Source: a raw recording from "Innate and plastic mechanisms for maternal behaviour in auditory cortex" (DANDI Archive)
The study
The authors image calcium in excitatory or inhibitory neurons of the auditory cortex of female mice while playing pure tones, pup distress calls, or calls morphed in tempo. They ask how much of the cortex's sensitivity to pup calls is innate, and how experience with pups and oxytocin shape it.

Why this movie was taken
It is one of many recordings from animals imaged before and after co-housing with a mother and litter. This C57BL/6 virgin female is pup-naive, at baseline before co-housing. Prototypical calls (most common interval between syllables) and non-prototypical calls were played; the session name lists j8a (prototypical) and j1a and j3a (non-prototypical). Sound times are not stored. One grey panel shows in vivo two-photon imaging of a calcium indicator (not named) in excitatory neurons; a cell brightens as calcium rises with firing. The clip is an excerpt, raw frames 328-561 of 1320, 232 frames over 59.14 s (about 0.26 s apart). It is a 3-frame running mean (0.8 s), lightly smoothed, with one fixed contrast, so brief events are blurred in time. Motion and bleaching are not corrected. Scale is not recorded; the picture may be rotated or mirrored.

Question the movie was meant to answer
Do excitatory neurons in the auditory cortex of a pup-naive female change their calcium signal while pup calls are played, and if so, which cells and when?

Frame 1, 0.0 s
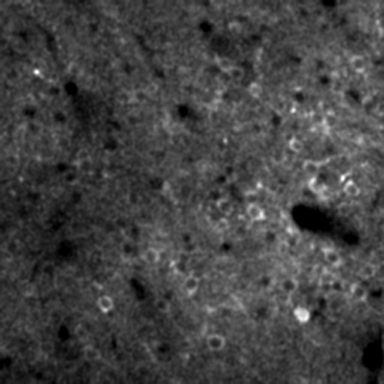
Excitatory neurons of the auditory cortex are sitting in a dense mesh of their own dendrites and axons, and most look quiet or only weakly active. Sound normally reaches such cells through the auditory thalamus and neighbouring cortical neurons, while local inhibition keeps firing sparse and brief. Each spike opens voltage-gated calcium channels, and the indicator turns the calcium entry into a brightening that outlasts the spike.

Many somata appear as thin rings because the indicator fills the cytoplasm but is largely kept out of the nucleus. The haze between them is neuropil, whose signal pools many fine processes. The large dark oval and its tail are probably a blood vessel, which holds no indicator; the smaller dark spots could be capillaries or unlabelled cells, such as interneurons or glia.

The brightest rings cluster beside that vessel, but one frame cannot separate recent firing from high expression. One soma below the vessel is filled right across, nucleus included, which in other preparations often marks overexpression or poor health, though strong activity is possible.

The experiment asks whether pup calls, at typical or altered tempo, drive these cells in a female without pup experience. Evidence would be transient brightening of particular somata above their own baseline; sound times are unknown.

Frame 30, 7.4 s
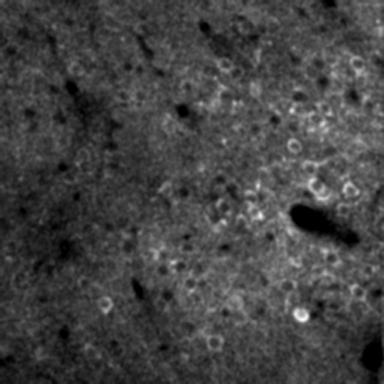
One neuron's branches undergo a brief, strong calcium rise: around 1.0–1.3 s, long thin processes fanning out from near the field's upper edge light up together, then fade into the neuropil by about 2 s. Their joint onset suggests one arbor, probably pyramidal dendrites. Back-propagating spikes or a dendritic calcium spike could open calcium channels along the branches, with pumps and exchangers then clearing the calcium. The parent soma is not identifiable, and an axon remains possible. Nearby somata and vessels stay in place, so a focus shift alone is unlikely.

A small patch with somata left of the large vessel also brightens, peaking at 1.5 s, and soon fades, perhaps from shared input. At 2.6–3.1 s a compact structure smaller than a soma, touching the bright ring above the vessel, flares together with a punctum below the vessel, while the ring itself does not change; a dendrite or axonal swelling is likely. Without sound times, none of these can be called a pup-call response.

Most other cells show no clear transient. Crisper rings at 6.1–7.4 s, after a blurrier moment near 4.6–4.9 s, probably reflect slight depth movement. The bright soma now has a stronger rim, so its nuclear filling is less certain than I suggested.

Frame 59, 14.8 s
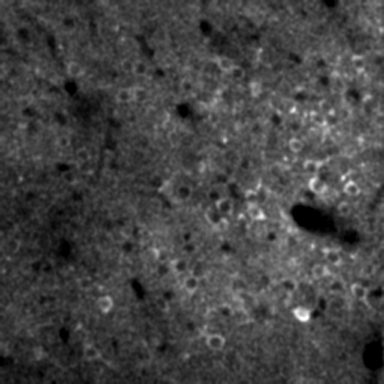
The network brightens as a whole: between about 8.2 and 10 s the neuropil over much of the field rises by roughly 5%, peaking near 9.2 s, then returns to baseline by 11 s. Neuropil pools many axons and dendrites, so this suggests a shared wave of input or firing too weak to see in most somata. The dark vessel interior does not brighten with it, so stray light is not the cause. The patch left of the large vessel that lit at 1.5 s peaks again at 9.2 s, and a punctum far across the field at 8.7–10.0 s.

By 10.0 s the compact structure beside the bright ring above the vessel, already active at 2.8 s, flares again, and several puncta appear along and below the vessel. The puncta have mostly faded by 11.3 s; the larger structure is nearly gone by 12.3 s. Their shared onset suggests branches of one neuron, or of a few co-active ones, crossing the plane. The larger structure is probably a thick dendrite, where more calcium could take longer to clear; axonal swellings could explain the puncta. The ring barely changes, so it is unlikely to be the source.

A weaker, 3% neuropil rise follows at 13–14.5 s. Strong somatic activity remains sparse, and any link to pup calls is unknown. The very bright soma changes shape by 14.8 s, probably through slight depth movement.

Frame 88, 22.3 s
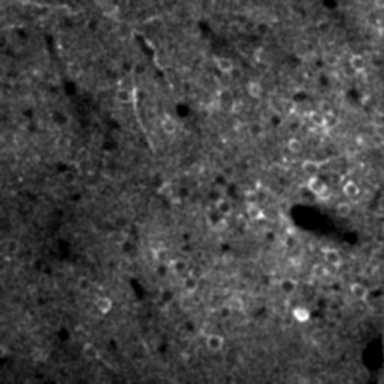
Much of the local network becomes active at once: the neuropil rises by about 7–8% across the field, peaking at 19.2 s and strongest in the weakly labelled part far from the large vessel. Within this wave a cell there, almost invisible at 18.4 s, flares into a bright ring by 18.9–19.2 s. A compact patch with somata nearer the field's centre brightens with it, the same place that lit at 1.5 and 9.2 s, and scattered puncta light in the same frames. The two brightest spots are nearly back to baseline by 21.0 s, which fits short bursts followed by calcium clearance. The shared timing favours common input over coincidence.

The compact structure beside the ring above the vessel had flared twice before this, at 15.4 and 16.9 s. At 21.5 s a ring well above the vessel appears, but neighbouring rings smear then and it fades as they sharpen, so a passing depth shift may have revealed it.

From 22.0 s the arbor near the upper edge lights up along the same branches as at 1.3 s, one passing a ring-shaped soma that stays dim. It is probably the same neuron firing again.

The bright rings by the vessel barely change, so resting brightness predicts activity poorly. The wave could be call-driven or spontaneous; without sound times this cannot be settled.

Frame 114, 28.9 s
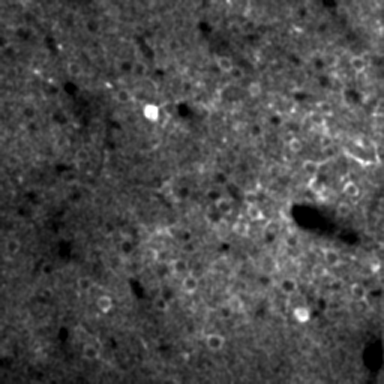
One previously silent excitatory neuron fires two strong bursts, giving the largest somatic calcium rise so far, while the surrounding network brightens with it. The cell cannot be picked out from the neuropil at 26.6 s and becomes a bright ring with a thin process, probably a dendrite, by 27.6–27.9 s. It dims partly by 28.4 s, then brightens beyond its first peak by 28.9 s. This dip and recovery suggest two separate bouts of spiking rather than one continuous burst. Its dark centre disappears at the second peak, perhaps through out-of-focus glow and display saturation, so a filled soma alone need not mean poor health.

The neuropil across the field follows a similar course, up about 6% at 27.6 s, lower at 28.4 s and rising again by 28.9 s. The neuron therefore probably shares its timing with many unseen processes and is not acting alone.

A small structure at the far edge, below the large vessel, brightens by 26.6–27.9 s and is dimmer at 28.9 s. Branched processes above that vessel, probably dendrites, light up at 28.9 s, as do puncta roughly in line with the active soma. The arbor seen at 22.3 s had faded by 23.3 s.

This grouped activity after several quiet seconds could reflect a call or spontaneous network drive; most somata remain at baseline.

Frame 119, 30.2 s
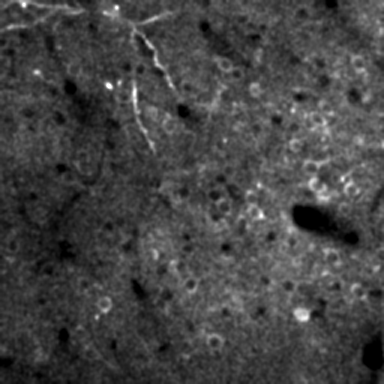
A network-wide activation ends as one arbor near the upper edge begins to fire. The strongly active soma stays very bright to 29.2 s, the same moment that the neuropil across the field peaks about 7–8% above baseline. The soma dims at 29.4 s and is a faint patch by 29.7 s, and the neuropil is almost back to baseline by 30.0 s. Both declines fit the end of spiking, with pumps and exchangers clearing the calcium. The soma remains dim once the tissue looks sharp again at 30.2 s, so defocus alone cannot explain its fall. The recurrent patch nearer the field's centre brightens with this wave, peaking at 29.4 s.

The puncta in line with this soma strengthen as it fades. The two farthest also lit at 19.2 s, when this soma was silent, so those probably belong to other neurons. The nearest is still bright at 30.2 s, where slower local clearance remains possible. The dendrite-like branches above the large vessel have faded by 29.4 s.

Long branches light up together at 30.0 s and brighten by 30.2 s along the course of the arbor seen at 1.3 and 22.3 s, probably as back-propagating or dendritic spikes load it with calcium. The silenced soma is an unlikely source, and nothing shows that one cell triggered the other. A call remains only one possible trigger.

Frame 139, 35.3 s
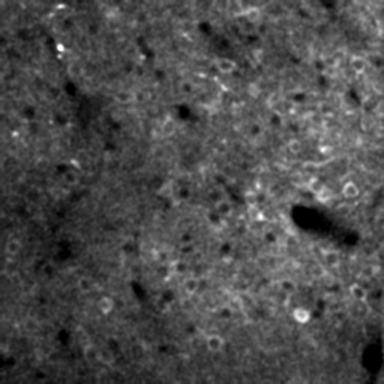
A neuron beside the large vessel fires a strong burst, and the whole network then brightens. The neuron's soma is an ordinary ring at 32.0 s, but by 32.3–32.8 s it is filled with signal and a long process, probably a dendrite, is lit along its length. Back-propagating spikes would explain calcium rising in both. By 33.5 s the process has faded and the dark nucleus is reappearing; the soma is still slightly raised at 34.6 s and close to rest by 35.3 s, about three seconds after its onset. This supports glow and saturation as the cause of transient filling. The thin process probably clears faster because of its high surface-to-volume ratio. The neuropil rises by about 4% alongside this burst.

The earlier arbor stays active to 31.0 s and is silent by 32.0 s. Its branches converge on a compact spot near the upper edge that leaves a faint patch, a candidate for its trunk or soma.

From 34.8 s the neuropil climbs steeply, reaching about 10% above baseline at 35.3 s. The rise spans the field but is strongest toward the upper edge, where new puncta and short segments, probably axonal swellings or dendrites, light up together. Several rings soften, so slight depth movement may add to it, but a broad, shared activation is likely. Its link to calls cannot be shown.

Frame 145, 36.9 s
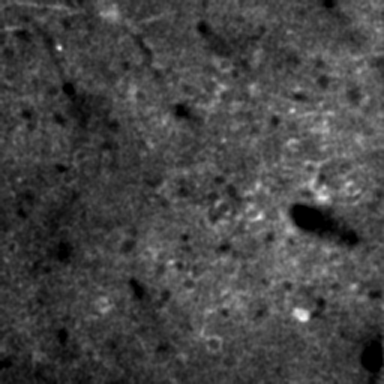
The broad activation subsides and the network turns quieter: the neuropil falls from about 10% above baseline at 35.3 s to about 2% by 36.4 s, the processes active at 35.3 s clear their calcium, and no soma fires a convincing new transient. The short segments nearer the field's centre fade first, by about 35.8 s. A compact structure above the large vessel, probably a thick dendrite cut across, dims from 36.1 s and is nearly gone by 36.6 s. The brightest punctum, far from that vessel, stays strong until 36.1 s and is still visible, though smaller, at 36.9 s. These staggered decays suggest separate processes with different spike counts or clearance rates. The first two declines begin while neighbouring rings are sharp, so they are probably real calcium falls.

From 36.4 s the tissue moves. The ring above the vessel doubles and several somata lose their outlines, as expected when averaging combines shifted planes, so their dimming does not show silencing. Thin processes appearing near the upper edge could be newly active dendrites or axons, or simply structures brought into focus. The brief wave and its end cannot be tied to a call or its absence.

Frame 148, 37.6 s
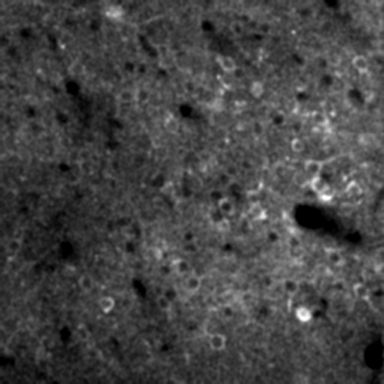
The excitatory network stays quiet as the tissue settles back into the imaging plane, so the cells sharpening together are not firing together. Between 37.1 and 37.4 s, ring-shaped somata reappear across the field, including the pair above the large vessel, and the capillary-like dark spots sharpen with them. Because those spots hold no indicator, their return points to recovery from motion, probably brain movement as the animal shifted, rather than a calcium rise. The reappearing somata hold steady to 37.6 s, confirming that their earlier dimming was not silencing.

The thin processes near the upper edge weaken as the rings return, which favours structures briefly carried into focus over newly active dendrites. The bright punctum far from the vessel is only a faint spot at 37.6 s in sharp tissue, so its calcium has probably largely cleared.

The very bright soma below the vessel now shows a dimmer centre, so its nucleus excludes at least some indicator; this further weakens my first suggestion of poor health. No call response is evident.

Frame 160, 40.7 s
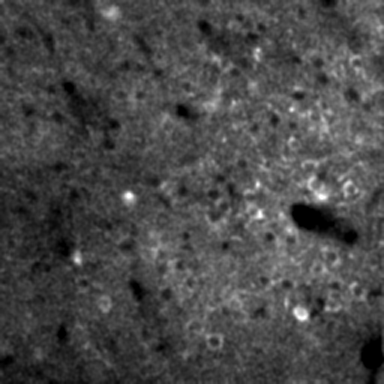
Two branching structures, probably dendritic arbors, load with calcium almost together, ending the quiet spell. From 38.1 s, long branches near the upper edge begin to brighten along the same paths as in earlier events; they peak at 39.2 s and are almost gone by 39.7 s. The compact body where these branches converge, first noticed at 31.0 s, brightens with them, which makes it a recurrently active trunk or soma. Nearer the field's centre, a separate structure with processes radiating from a compact hub brightens over the same period, and the hub is still strong at 39.7 s. Neighbouring rings stay sharp, so these are real calcium rises. Back-propagating or dendritic spikes could produce them, with calcium clearing more slowly from the thicker hub. The neuropil rises by about 6% at the same time, mostly in the half of the field around these two structures, so shared input is more likely than coincidence.

Movement blurs the tissue at 40.2 s. By 40.7 s two compact structures in the poorly labelled region shine strongly, probably firing somata or thick dendrites, and the neuropil is still raised. The tissue is displaced, so a plane change may contribute. A ring just beyond the dark spot next to the very bright soma is also becoming visible, again with focus a possible cause. No call link can be shown.

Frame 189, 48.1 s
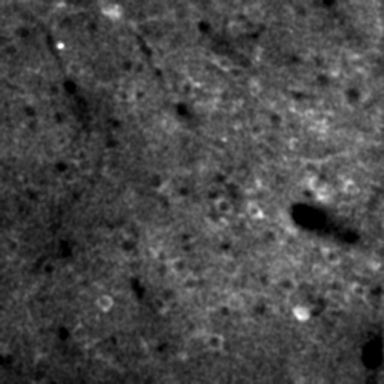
The excitatory network falls quiet, then the recurrent arbor near the upper edge fires again. The two compact structures that shone at 40.7 s are largely gone by 42.0 s; because the tissue sharpened over the same period, calcium clearance and a return to the usual plane cannot be separated. The soma beyond the dark spot next to the very bright one strengthens to about 42.0 s and fades through 45.6 s. Its slow decay among mostly sharp rings suggests some real calcium load, though focus also changed. The spot touching the ring above the large vessel keeps fading to 43.3 s, probably real clearance.

From 43.3 to 45.6 s the neuropil stays close to its resting level and no soma starts a convincing transient, which fits strong inhibition or weak drive.

From 46.9 s the long branches, their junction and the compact body beside it brighten along the same course as at 1.3, 22.3, 30.2 and 39.2 s. They peak at about 47.4 s and have mostly faded by 48.1 s, a brief event that fits one short burst loading a single arbor. A very bright punctum farther out along the edge lights at the same time; it is the one that lit with the broad wave at 35.3 s, and it persists at 48.1 s, perhaps as a thick dendrite or an axonal swelling still holding calcium. Softer rings at 48.1 s indicate depth movement, not silencing. No call link can be shown.

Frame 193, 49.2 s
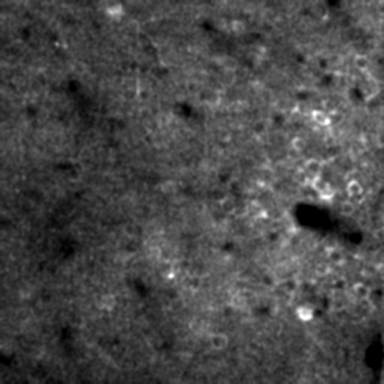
The tissue shifts relative to the imaging plane, so most of this interval shows different parts of the same network rather than a wave of firing. By 48.9 s somata and indicator-free capillary-like spots far from the large vessel lose their edges together, while rings near it are sharp by 49.2 s. This opposite change suggests that the brain tilted or deformed, probably as the animal moved.

One soma well above the large vessel is the best candidate for real activity. A diffuse patch at 48.1 s becomes brighter and more compact by 48.6 s, before the strongest blur, then a bright ring by 48.9 s. A short burst could explain this, but a ring at the same place also appeared at 21.5 s, during another shift, and faded as the tissue sharpened. The cell may therefore lie just off the usual plane and enter it when the brain moves.

The persistent punctum shrinks from 48.4 s and is almost gone by 49.2 s. Its decline begins while nearby dark spots are still sharp, so calcium clearance probably contributes. A new punctum and thin processes appear during the displacement, so their activity, like any call response, remains unproven.

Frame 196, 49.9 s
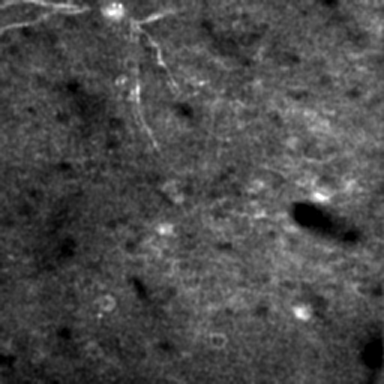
One neuron near the upper edge probably fires, loading much of its dendritic arbor with calcium only about two seconds after its last event. Between 49.2 and 49.4 s, long branches light up on both sides of a compact bright body, then strengthen by 49.7 s. Returning focus may help reveal them at first, but their further brightening while many rings and dark spots remain sharp supports a real calcium rise. The branches follow the course of the recurrent arbor and point toward the body, which has brightened with them in each recent event. That makes it the best candidate yet for the parent soma or thick trunk, though no continuous connection is visible. Back-propagating or dendritic spikes could produce this pattern.

The soma well above the large vessel dims by 49.4 s although its ring stays distinct, compatible with either a brief burst or a cell leaving the plane. The punctum nearer the field's centre fades by 49.7 s as a patch above it brightens. This is the place that lit at 1.5, 9.2, 19.2 and 29.4 s, so it probably holds one repeatedly recruited cell or small group; most of those events came with a broad rise of the neuropil, which is raised again now. By 49.9 s, doubled branches and smeared rings show renewed tissue movement. No call link can be shown.

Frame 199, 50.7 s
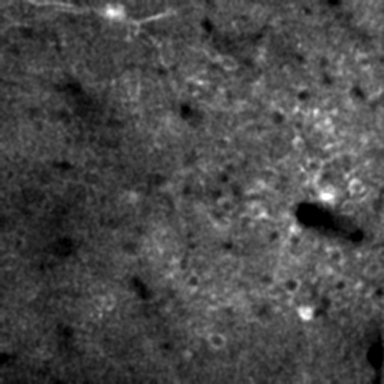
The arbor near the upper edge is clearing its calcium after its burst, while the compact body among its branches stays loaded. The long branches reaching toward the field's centre weaken steadily from 50.2 s and are almost gone by 50.7 s, whereas the body and a short branch beside it remain bright. Thin dendrites should clear faster than a soma or thick trunk because of their high surface-to-volume ratio, so this pattern modestly supports the body as the parent. However, several branches meet at a junction just beside it rather than visibly joining it, so the link remains unproven.

The tissue is also returning to its usual plane near the large vessel: rings and indicator-free spots sharpen together by 50.7 s, which is refocusing rather than firing. A ring far from the vessel blurs at the same time, so tilt may have contributed to the branches' fading. The patch nearer the field's centre has also faded by 50.4 s, with movement again a possible contributor. No new somatic transient or call link is evident.

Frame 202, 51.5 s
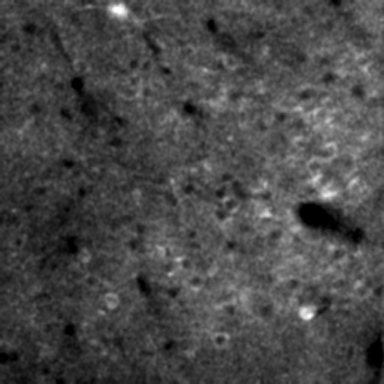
The brain is again moving relative to the imaging plane, so most changes reflect a different slice of the network rather than new firing. Far from the large vessel, dark spots and narrow tracks, probably capillaries, sharpen from 50.9 s, and a speckled patch there resolves into a ring-shaped soma by 51.5 s. Meanwhile, the paired rings above the vessel lose their outlines. These opposite changes support tilt or deformation over a simple depth shift, and the refocusing at 50.7 s did not last.

The recurrent arbor's branches are almost gone by 51.5 s, but the compact body stays very bright. Calcium clearing faster from thin dendrites fits, yet a capillary-like track emerging beside the arbor shows that the plane changed there too. The body's persistence through this shift favours a soma or thick trunk still loaded with calcium.

The bright spot touching the vessel dims, with clearance and defocus inseparable. No soma shows a convincing new transient, so no call response is evident.

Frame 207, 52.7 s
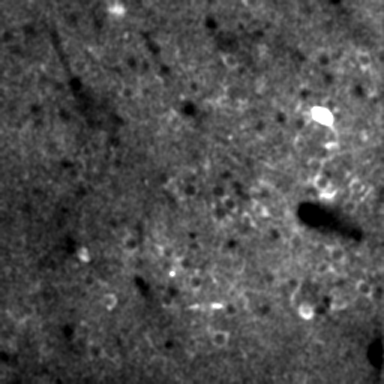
One excitatory neuron well above the large vessel fires a very strong burst. Its soma cannot be picked out at 51.5 s, is a bright ring around a dark nucleus at 51.7 s, starts to fill at 52.0 s and is solid from 52.2 to 52.7 s. Refocusing may have helped reveal the ring, because its neighbours sharpen at 51.7 s, but they do not share its later rise, so the calcium load is real. The filled nucleus is probably glow and display saturation, which also hide whether firing continues.

A tapering process, probably a dendrite, lights up toward the vessel by 52.0–52.2 s, as back-propagating spikes would produce. It ends near a compact spot at the edge of a neighbouring ring, which could be its continuation or part of that cell.

Far from this neuron, a punctum, short aligned segments and a small soma also brighten by 52.5 s. This may reflect shared drive, although the tissue is sharpening too. The compact body near the upper edge dims, suggesting clearance. No call link can be shown.

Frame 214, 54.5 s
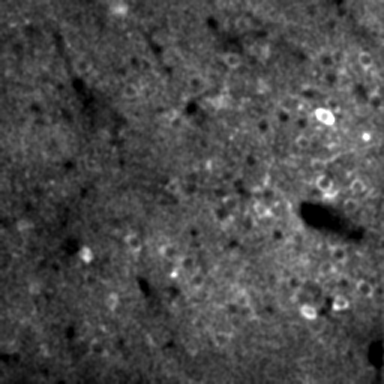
The strongly firing neuron above the large vessel has probably ended its burst and is clearing calcium. Its soma stays saturated to 54.0 s, then a dimmer nucleus reappears at 54.3 s and widens by 54.5 s, while its process fades almost completely. The compact spot below it also fades, modestly favouring a continuation of that dendrite, although the plane shifted between 53.3 and 53.8 s, sharpening several nearby rings.

A second neuron is now active: the soma separated by a dark spot from the very bright one below the vessel brightens at 53.0–53.3 s, before that shift, so its calcium rise is probably real. It remains bright at 54.5 s, suggesting continued firing or slow clearance.

A faint spot beyond the first neuron flares by 53.8 s, perhaps helped by refocusing, but its shrinkage by 54.5 s among sharp rings suggests calcium clearance in a dendrite or axonal swelling. The aligned segments, already weaker by 53.3 s, are gone by 53.8 s. This staggered activity still has no demonstrable link to calls.

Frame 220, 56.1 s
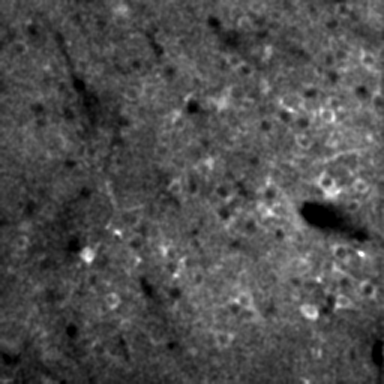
The two recently active neurons are clearing their calcium, while a few fine processes elsewhere begin to brighten. In the strongly firing cell above the large vessel, the dark nucleus keeps widening until, by 56.1 s, only a thin, dim ring remains. This gradual decline, about two seconds after saturation ended, fits pumps and exchangers removing a large calcium load with little further firing. The round spot beyond it shrinks to almost nothing by 55.6–55.8 s, as expected of a small dendrite or axonal swelling. The second neuron, below the vessel, is dimmer by 55.3 s and a faint ring by 56.1 s, so its burst has probably ended too.

From 55.8 s, a punctum below the vessel's tail and a short segment beside the first soma appear. Far from the vessel, thin branches and a bright punctum emerge by 56.1 s, perhaps parts of one arbor. Rings and dark spots shift and sharpen at the same time, so a plane change may contribute. No soma starts a convincing new transient, and no call link can be shown.

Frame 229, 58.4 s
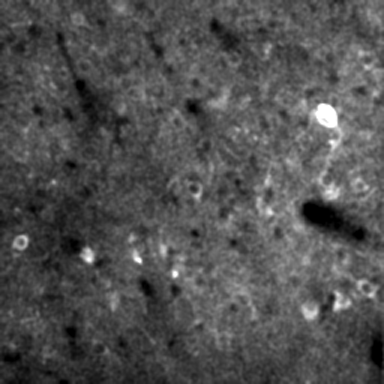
The neuron well above the large vessel that burst at 51.7 s fires a second very strong burst, as several cells and processes elsewhere also become active. Its soma, at the same place in the tissue and only a modest ring at 56.1 s, brightens by 57.9 s and is saturated by 58.4 s. A winding process, probably a dendrite, then lights up toward the ringed cells beside the vessel, as back-propagating spikes would produce. A compact spot along that path brightens earlier, by 57.3 s, perhaps through local dendritic input, although it could be another cell's process or a plane change.

By 58.4 s a far-edge soma becomes a bright ring, and the second neuron, beyond the dark spot next to the very bright soma, brightens again. Puncta and short segments in the region between them strengthen from 57.6–57.9 s. The grouping around 52.5–53 s also joined the first and second neurons within about a second, so shared drive may recur. The branches and punctum that emerged at 56.1 s have faded by 57.3 s.

Many rings near the vessel soften by 58.4 s, so the plane has shifted, but that cannot easily explain the saturated soma. Without sound times, a call response remains unproven.

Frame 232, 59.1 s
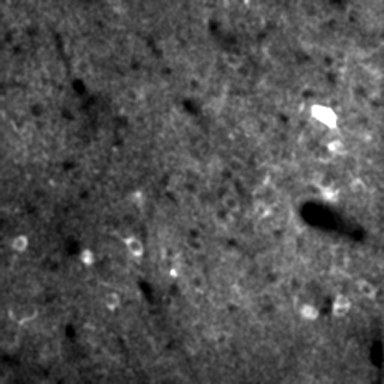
The strongly firing neuron above the large vessel stays loaded with calcium to the end of the clip. Its last dimmer streak fills in by 58.6 s, and saturation then hides whether spiking continues. Its winding dendrite is largely lost by 58.9 s, while the compact spot along its path persists. Faster clearance from a thin process may contribute, but the soma's outline also becomes angular and a ring near the field's centre vanishes, so the plane has clearly shifted.

Far from the vessel, a bright short segment gives way to a ring-shaped soma with a small process by 59.1 s. The segment was therefore probably part of this cell, or a process touching it. Another ring and a curved process appear alongside, more likely refocusing than new firing. The far-edge soma and the second neuron below the vessel, still bright at 58.9 s, both dim slightly by 59.1 s.

Across the clip, strong firing was sparse, involving a few excitatory neurons and arbors at a time, but several of these events came with brief neuropil rises shared by most of the field. Without sound times, pup-call responses remain undetermined.

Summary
Strong firing in these auditory cortex neurons is sparse, but the network also brightens as a whole. Brief neuropil rises of about 5–10% cover most of the field near 9.2, 19.2, 27.6, 29.2, 35.3 and 39–41 s, with smaller ones between. The vessel interior does not brighten and each rise has its own pattern in the tissue, so many axons and dendrites are probably co-active. Spikes probably open calcium channels in soma and dendrites; pumps and exchangers then clear the calcium, apparently fastest from thin branches.

One arbor near the upper edge lights up at about 1, 22.5, 30.5, 39.2, 47.4 and 49.7 s. A patch with somata left of the large vessel brightens at 1.5, 9.2, 19.2, 29.4 and 49.9 s. Single somata fire at 19.2 s, in two bouts at 27.1–29.4 s, and at 32.3–34 s. The network is quiet at about 36.5–38 and 43–46 s.

From 48.9 s the tissue repeatedly shifts or tilts, so some cells change because the plane changed. A neuron well above the large vessel nevertheless bursts convincingly at 51.7–54 s, and very probably the same cell bursts again from 57.9 s to the end. A soma below the vessel peaks at 53.8 s, fades, and is bright again at 58.6 s.

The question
The movie answers this partly. Some excitatory neurons clearly change their calcium signal during this call-playing session: the somata at 19.2, 27.1–29.4, 32.3 and 51.7–54 s and from 57.9 s, the patch, and the recurrent arbor. There are also population-wide rises, so the activity is not only scattered single cells. The rises near 9.2, 19.2, 29.2, 39.2 and 50.2 s are about 10 s apart. In five other recordings of this dataset, counted from each recording's own start, neuropil also tends to peak about one second after every 40th frame (10.2 s), clearly in another session of this mouse and in one other mouse, weakly or not in the rest. A timing shared between separate sessions points to the experimental schedule, possibly the sounds, rather than spontaneous activity. It remains an inference, because sound times are missing, and the largest clear rise, at 35.3 s, does not fit. Which call type was played, and which cells truly respond, cannot be told; movement and spontaneous drive remain possible for single events. One pup-naive excerpt cannot separate innate sensitivity from experience.

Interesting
1. Neuropil may carry a call response that few somata show. In rat auditory cortex, sounds drive high firing in fewer than 5% of neurons at a time (PMC2214813), and in mouse visual cortex neuropil responses are more reliable than those of nearby somata (PMC5519560). I am fairly confident of the rises and moderately confident of the 10 s timing. Averaging the full recordings on the true sound times would test it.

2. One arbor fires repeatedly, with a compact body at its base that brightens with it and outlasts it, probably its soma or trunk. The same arbor and body light up in another session of this mouse. Its irregular intervals, about 2 to 21 s here, argue against a fixed rhythm, and its events mostly miss the 10 s schedule, so it is a poor candidate for a simple call response. A z-stack and faster imaging would test the connection.

3. Resting brightness predicts firing poorly. The very bright soma below the vessel shows no clear transient, while strong bursts come from dim cells. I am moderately confident; expression, baseline calcium or poor health could explain the bright cell. A calcium-insensitive second fluorophore and targeted electrical recording would help.

4. More somata are bright together at 58.4–59.1 s than in earlier frames, after tissue movement. Arousal or movement could change cortical drive, but a new plane may simply reveal other cells. I have low confidence. Motion-corrected volumetric imaging with running and pupil tracking would distinguish these.

